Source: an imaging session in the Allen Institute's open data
# Fast running reverses which vertical stripes some inhibitory cells of visual cortex prefer

For an hour a mouse looked at motionless stripes while 488 inhibitory neurons in its primary visual cortex were recorded. Such cells are often pictured as a blunt brake that follows the general level of activity. Many of these were more particular. They reported which way the stripes lay, and they also told apart two gratings of the same orientation, long after each had appeared.

That finer signal had a strange property. When the mouse ran fast, cells that had preferred one vertical grating switched to the other, and they leaned back when it stopped. Their preferences among horizontal gratings hardly moved. The likeliest explanation, untested here, is that the eye sits in a different place during running and that inhibition follows the image on the retina.

A second surprise came in the last 20 seconds. The stripes were taken away, and a fifth of the cells held a higher level of activity than they had ever sustained during the task.

## The circuit and the experiment

Cortical inhibition comes from several families of cells. Other work has shown that parvalbumin (PV) cells inhibit the bodies of excitatory neurons, somatostatin (SST) cells inhibit their dendrites, and VIP cells mainly inhibit other inhibitory cells. Further families, including Lamp5 and Sncg cells, are common near the surface. In this five-month-old male mouse, the calcium indicator jGCaMP8s was targeted to all inhibitory neurons without distinction, so every family name below is a guess.

The cells lay in eight planes, 400 µm across, at nominal depths of 28 to 304 µm, roughly from layer 1 to the bottom of layer 2/3. Each plane was imaged about 11 times a second. Activity is given as percent change in fluorescence (ΔF/F).

The mouse was head-fixed on a running wheel, at an early stage of learning a change-detection task. A static grating stayed on the screen and turned by 90° at unpredictable moments, 258 times in all, typically nine seconds apart. A lick within a second earned water. A premature lick restarted the wait.

Each orientation came in two versions, here called A and B, half a turn apart. Half a turn leaves orientation unchanged but can exchange the places of light and dark stripes. I assume that it did so, and I follow the usual convention that 0° is vertical. The pictures themselves were not available.

The mouse divided the hour in two. For about 35 minutes it mostly sat or walked, licked often, and caught 106 of 109 changes, not counting those that came with free water. It guessed a great deal: premature licks ended 77% of trials, and it answered 10 of 20 sham changes. Then it gave up, caught only 5 of 133 changes, and alternated between standing still and running at about 32 cm/s.

## 1. Inhibition keeps reporting the grating on the screen

The cells' interest in a grating long outlived its arrival. Between 3.5 and 6.4 seconds after a change, 44% of cells still distinguished the two orientations, after allowing for running and slow drift. They were evenly divided, with 100 favouring vertical and 115 horizontal.

The version of the grating mattered about as much. While the mouse was working and moving little, 58% of cells distinguished the two horizontal versions and 31% the two vertical ones. In these cells the difference was typically 11 to 12% ΔF/F. Selectivity for the vertical version grew with depth, from 18% of cells in the top two planes to 40% in the bottom three.

A readout of the population, meaning a weighted sum of the cells tested on presentations it had not learned from, named the orientation correctly in all 257 cases and the horizontal version in all 128, but the vertical version in only 107 of 129. Where a grating lasted long enough, orientation could still be read after 20 seconds, in 32 of 33 cases.

Unlike orientation preference, version preference was lopsided. Of 284 cells that distinguished the horizontal versions, 242 favoured the same one. The probable reason is that so small a patch of cortex looks at one small part of the screen. Its inhibitory cells pool input from neighbours that all face much the same stripe or edge. Pooling blurs orientation, which is intermingled in mouse cortex, but it need not blur what the neighbours have in common.

## 2. Fast running reverses the preference for vertical stripes only

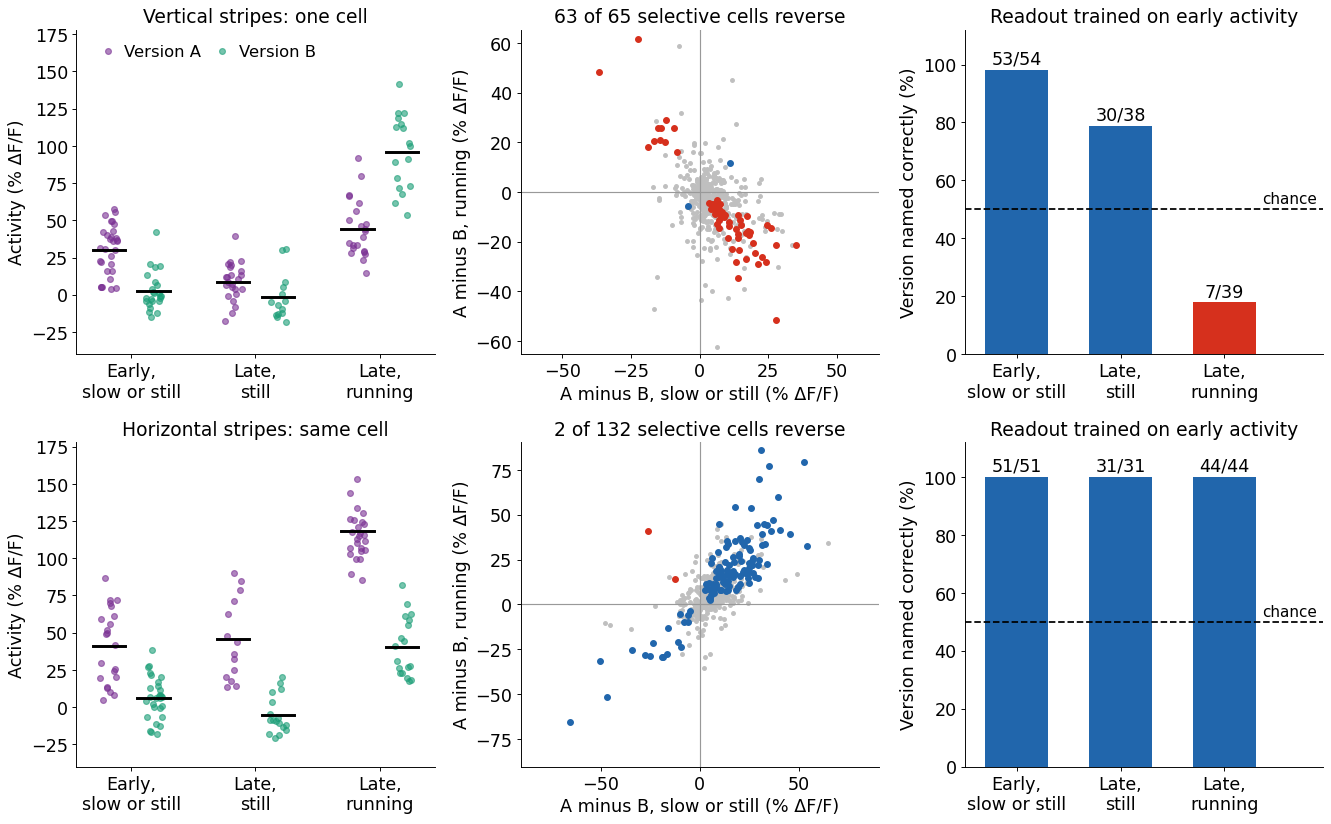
The left panels show one of the clearest cells, with one dot for each presentation. With vertical stripes it preferred version A when the mouse was slow or still, and version B when the mouse ran faster than 15 cm/s. With horizontal stripes it always preferred A.

Other cells did the same (middle panels). Sixty-five cells, 13% of the total and nearly all at 150 µm or deeper, clearly distinguished the vertical versions in both states, and 63 of them reversed. Fifty-two went from A to B and eleven from B to A. Of 132 cells that distinguished the horizontal versions in both states, only two reversed.

A readout built on the early, quiet period therefore failed in a telling way (right panels). It named the vertical version correctly in 53 of 54 early presentations, but in only 7 of 39 during running, far worse than guessing. The information was still present, since a readout built on running periods scored 39 of 39. For horizontal stripes the early readout made no errors in any state.

Time, boredom and drift of the microscope do not explain this by themselves. In the pauses between late runs, 58 of the 63 cells leaned back towards their original preference, and the early readout recovered to 30 of 38. Twenty-one vertical presentations included both standing and running, and in 18 the population shifted in the predicted direction while the screen stayed the same. The reversal also survived stronger removal of background fluorescence.

Walking was not enough. At 8 to 15 cm/s in the working period the readout was still right in 13 of 14 presentations, whereas above 40 cm/s it was right in 1 of 15. Fast running came almost only after the mouse gave up, so a working mouse might not show the reversal.

The reversal is not ordinary amplification. Running raised the activity of 78% of cells and lowered that of 6%, in line with earlier work on PV, SST and VIP cells (Pakan and colleagues, 2016). Amplification would not flip a preference, still less for one orientation alone.

A sideways shift of gaze would do exactly that. Moving the eye sideways by about one stripe exchanges light and dark in a vertical grating and leaves a horizontal grating unchanged. Head-fixed mice are known to move their eyes almost wholly along this axis: in one large survey, 96.6% of saccades were within 45° of horizontal (King and colleagues, 2023). My guess is that this mouse held its eye in one position at rest and another when running. No record of eye position was available to test this. If it is right, part of what looks like an effect of brain state on these cells is a change in what they see.

## 3. Removing the grating uncovers two opposed populations

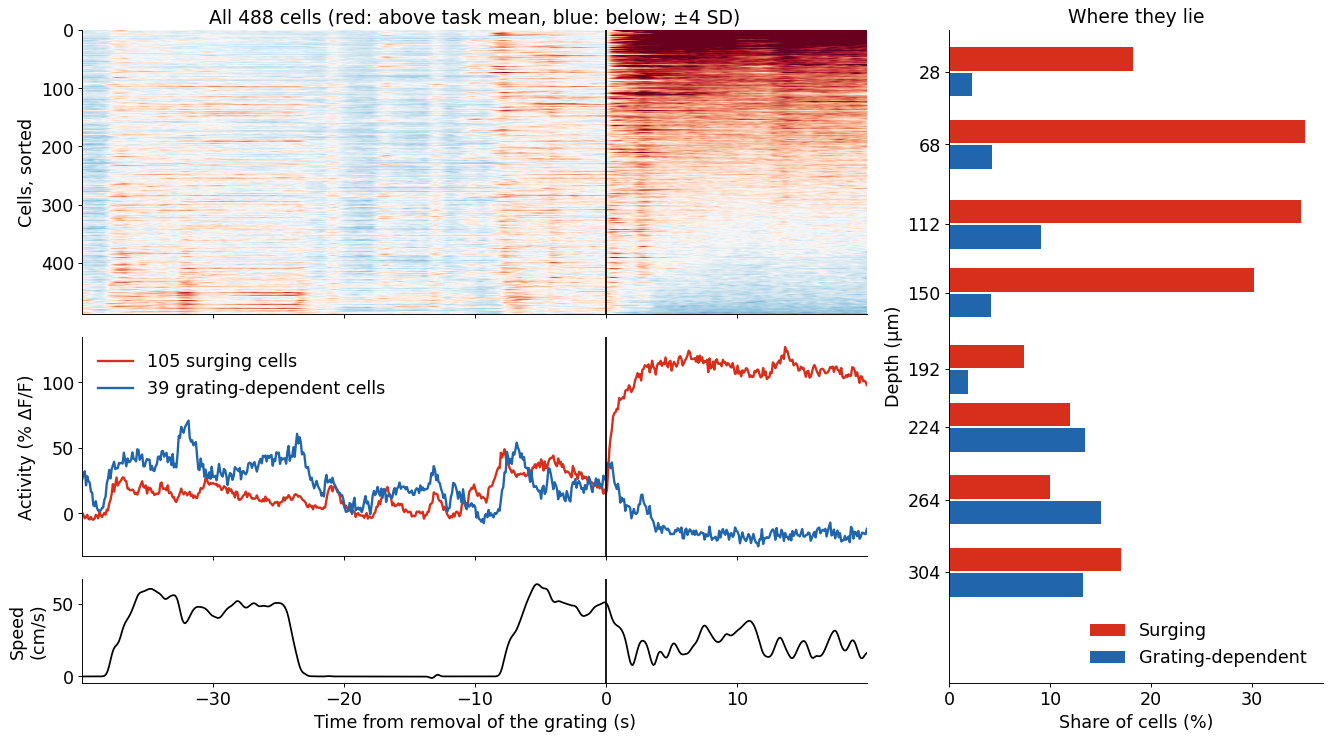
When the task ended and the grating went off, 105 cells (22%) rose to a level higher than in any 15-second stretch of the preceding hour. For comparison, no stretch within the task held the hour's peak for more than about 60 cells. The surging cells averaged 112% ΔF/F, against 19% during the task. They were halfway up in about half a second and were still near their plateau when recording stopped 20 seconds later.

Running did not drive them, for the mouse slowed from 50 to 22 cm/s, although it did begin licking again six seconds later. Stray light is also an unlikely cause. Raw fluorescence rose 28% in these cell bodies and only 5% in the surrounding tissue.

Thirty-nine cells (8%) fell into the lowest hundredth of their range, a fall deepened by subtracting that brighter background. All 39 had also been quieter before the first grating appeared than in the minutes after it, so their activity seems to depend on the stripes.

The groups differed in ways that played no part in picking them out. Surging cells made up 31% of the upper four planes and 12% of the lower four, whereas 25 of the 39 grating-dependent cells lay in the bottom three. Grating-dependent cells answered an orientation change five times more strongly, 18% against 3.6%. During the task, cells within each group fluctuated together, with mean correlations of 0.36 and 0.27. Between the groups the correlation was just 0.03.

Other work suggests identities. VIP cells are suppressed by high-contrast gratings and have contrast preferences complementary to those of SST cells (Millman and colleagues, 2020). Sncg cells are suppressed by gratings, while responsive PV and SST cells are almost always excited (Bugeon and colleagues, 2022). The grating may have kept SST-like cells active for an hour, and they may have held down a superficial population of VIP-like or Sncg-like cells.

Simple release is not the whole story, however. Before the first grating, the surging cells sat at only 23%, although the mouse was running then too. The surge may need an hour of adaptation, or arousal at a vanished stimulus, or a screen that differed in brightness from the one at the start. It happened once, and these causes cannot be separated.

## 4. Deep cells answer a change fastest, and few cells ignore everything

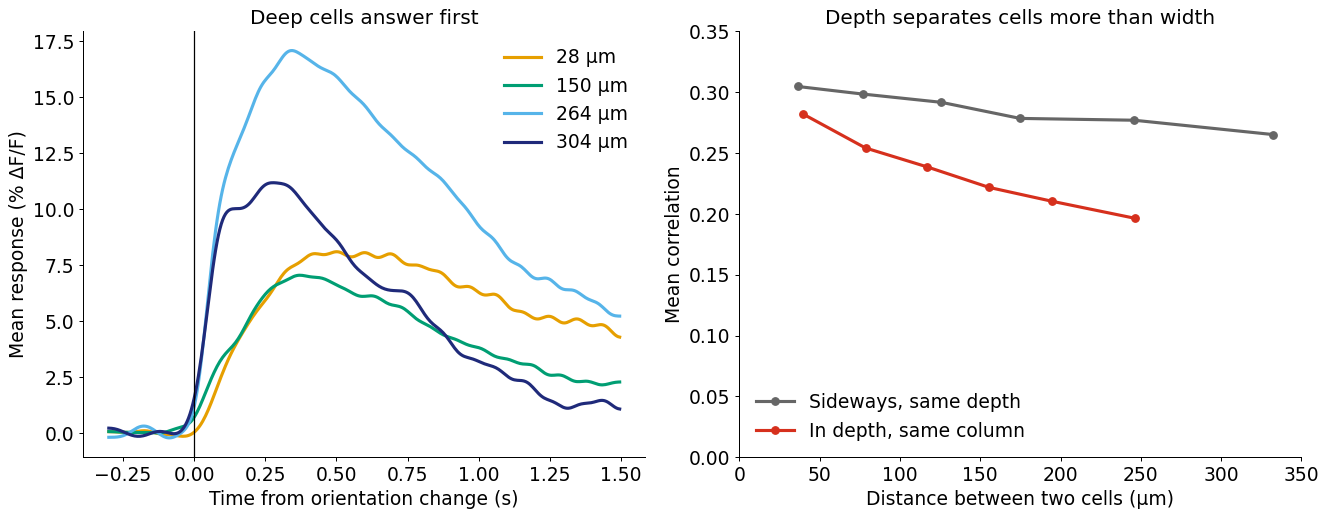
An orientation change excited 80% of cells, by a median of 6% ΔF/F over the first three-quarters of a second. With stronger removal of background fluorescence the share was 62%. The response was largest at 264 µm, about twice the average over all cells.

It was also fastest at the bottom (left panel). Cells at 304 µm reached half their peak about 110 ms before cells at 28 µm, with a 95% interval of 80 to 145 ms. Those two planes were scanned at the same instant, so the lag does not come from the microscope. Much of it reflects a steeper rise, since all planes but the topmost began to respond within about 20 ms of one another. Deep cells may get more direct drive from layer 4, where visual input mainly arrives, and superficial cell types may have slower firing or calcium signals.

Suppression by a change was uncommon and weak. Thirty-one cells (6%) dipped, by a median of 3%. The count is uncertain: only eight dimmed before the glow of the surrounding tissue was subtracted, and stronger subtraction raised the share to 14%.

True indifference was rarer. Just 14 cells (3%) showed neither a response to changes nor a preference among the gratings, and none lay deeper than 192 µm. Twelve of them followed licking, reward or running, and nine rose into the top hundredth of their range when the grating went off.

## 5. Depth separates cells more than sideways distance does

The cells shared much of their moment-to-moment activity. Nine pairs in ten were positively correlated, with a mean of 0.24, or 0.14 after stronger removal of background. Within a plane, distance mattered little (right panel above). Near neighbours correlated at 0.30, and cells about 250 µm apart at 0.28. The same separation in depth brought the correlation down to 0.20.

Part of that fall arises because the deepest cells were weakly correlated even with one another. But the planes at 68 and 224 µm each had an internal correlation of 0.34, and only 0.25 between them.

Even so, depth accounted for only 5% of the variation among pairs. Surging and grating-dependent cells in the same plane were uncorrelated (0.01), while surging cells about 200 µm or more apart in depth correlated at 0.28. Probably intermingled families each share widespread inputs, and their mixture changes gradually with depth.

## 6. The network swells with each guess, and again after reward

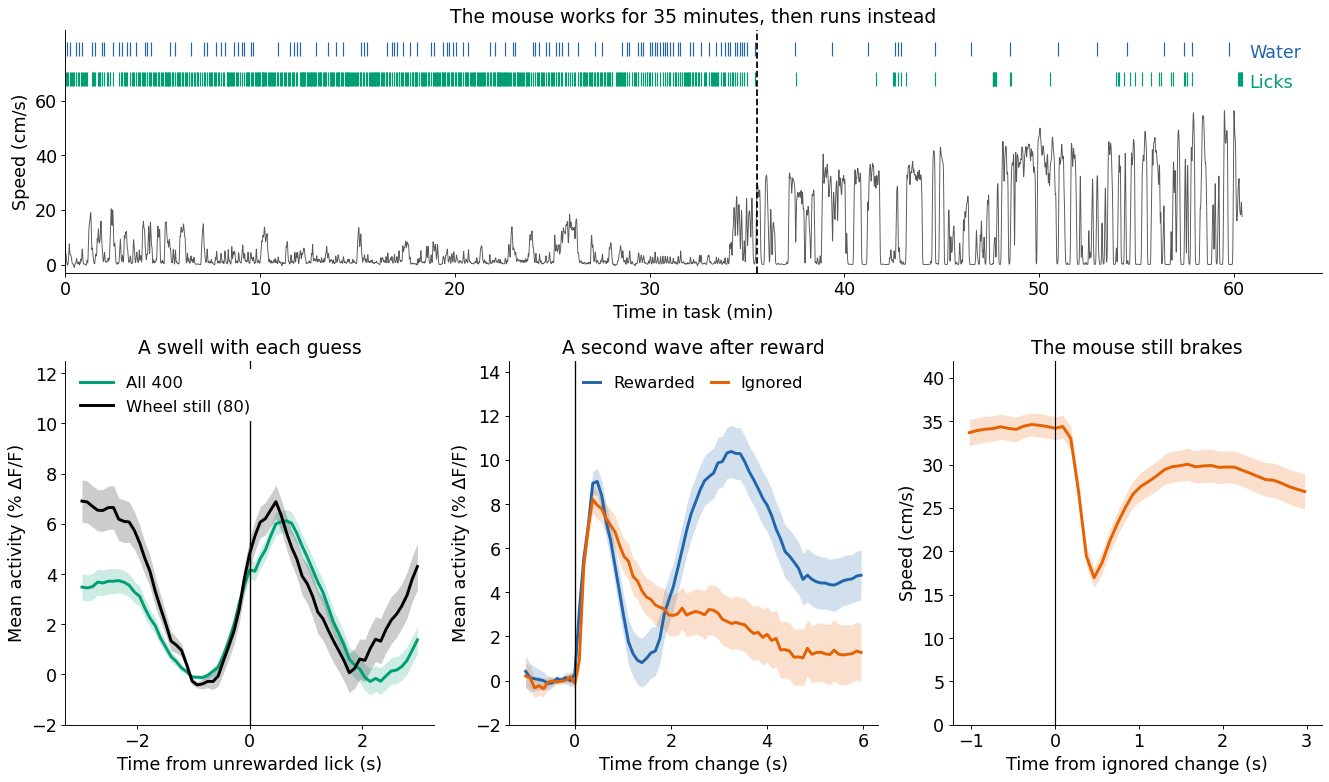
While it was working, the mouse tried the spout with a lick or two about every three seconds. Across 400 of these unrewarded guesses, with nothing changing on the screen, 88% of cells rose and fell with the act (lower left). Activity was lowest 0.8 seconds before the lick, was already climbing when the tongue arrived, and peaked about 0.65 seconds afterwards. The swing averaged 5.7% ΔF/F, close to the 6.7% evoked by a real change.

It was just as large on the 80 guesses made with the wheel still but for a twitch. Licks that did not restart a trial gave a similar swing, so it is not a signal of the penalty. When the mouse gave up, the power of the population's fluctuations at this rhythm roughly halved.

Because the rise precedes the lick, it probably reflects preparation, arousal or accompanying movements. The cells most strongly driven by changes also swelled most (rank correlation 0.59). A sideways eye movement is unlikely to be the main cause, since horizontal stripes gave about the same swell as vertical ones.

Rewarded changes produced two waves (lower middle). The visual response collapsed almost to baseline at 1.4 seconds, in the midst of drinking. Then 74% of cells rose again, and the population peaked at 3.3 seconds, about 10% above baseline and at least as high as the first wave. The second wave appeared even when the wheel was slowing. It was half grown at 2.1 to 2.3 seconds whether licking stopped near 2.2 or 3.2 seconds, but after the longer drinks it peaked about 0.7 seconds later.

This wave recruited 95 of the 105 surging cells but only 8 of the 39 grating-dependent ones. Guesses favoured the opposite group, raising grating-dependent cells by 10% and surging cells by 4%, so the two swells probably have different sources. Reward is known to activate VIP cells across the cortex, with slow responses especially common in visual cortex (Szadai and colleagues, 2022), which fits the second wave. The eight rewards that the mouse sampled promptly after giving up brought no comparable rebound, but they drew only about four licks each, against 15 earlier. The wave may need eager drinking or the working state.

## 7. After the mouse gives up, the cortex still reports the change

The collapse in performance was not a failure to see. The population responded about equally to 104 early rewarded changes and 121 late ignored ones, at 7.0% and 6.4% ΔF/F. Largely the same cells did the responding, with a correlation of 0.83 across cells. A readout of orientation built on the working period was right on 95% of ignored changes.

The equal averages do conceal an effect of state. With the mouse nearly stationary, the response fell from 8.1% while it worked to 4.8% after it had given up, although licking and the passage of time are mixed into this comparison. Movement had no consistent effect. Late running raised the response to 7.6%, but changes that found the working mouse already moving added only about 4% to a high baseline.

The mouse's legs also gave it away (lower right). On 56 of the 62 ignored changes that came while it was running, it slowed by more than a quarter, typically from 35 to 19 cm/s within half a second. Such slowing occurred at 13% of random running moments and at 5 of 15 sham changes. The braking could be an inborn reaction to sudden visual events or the remnant of a learned stop to drink. Either way, the change still reached the motor system. What had probably faded was thirst.

## What one session can say

These results come from one patch of cortex in one mouse on one day, with no view of the excitatory cells, the pupil or the direction of gaze. The lasting grating signal, its reversal with running and the swell around licks each rest on many repeated events. The surge rests on one. The proposed eye shift, the cell identities and the connections between the two populations remain guesses.

The first of these is easy to test. If gaze causes the reversal, eye position should predict the cells' vertical preference better than running speed does, and much wider stripes should largely remove the flip.

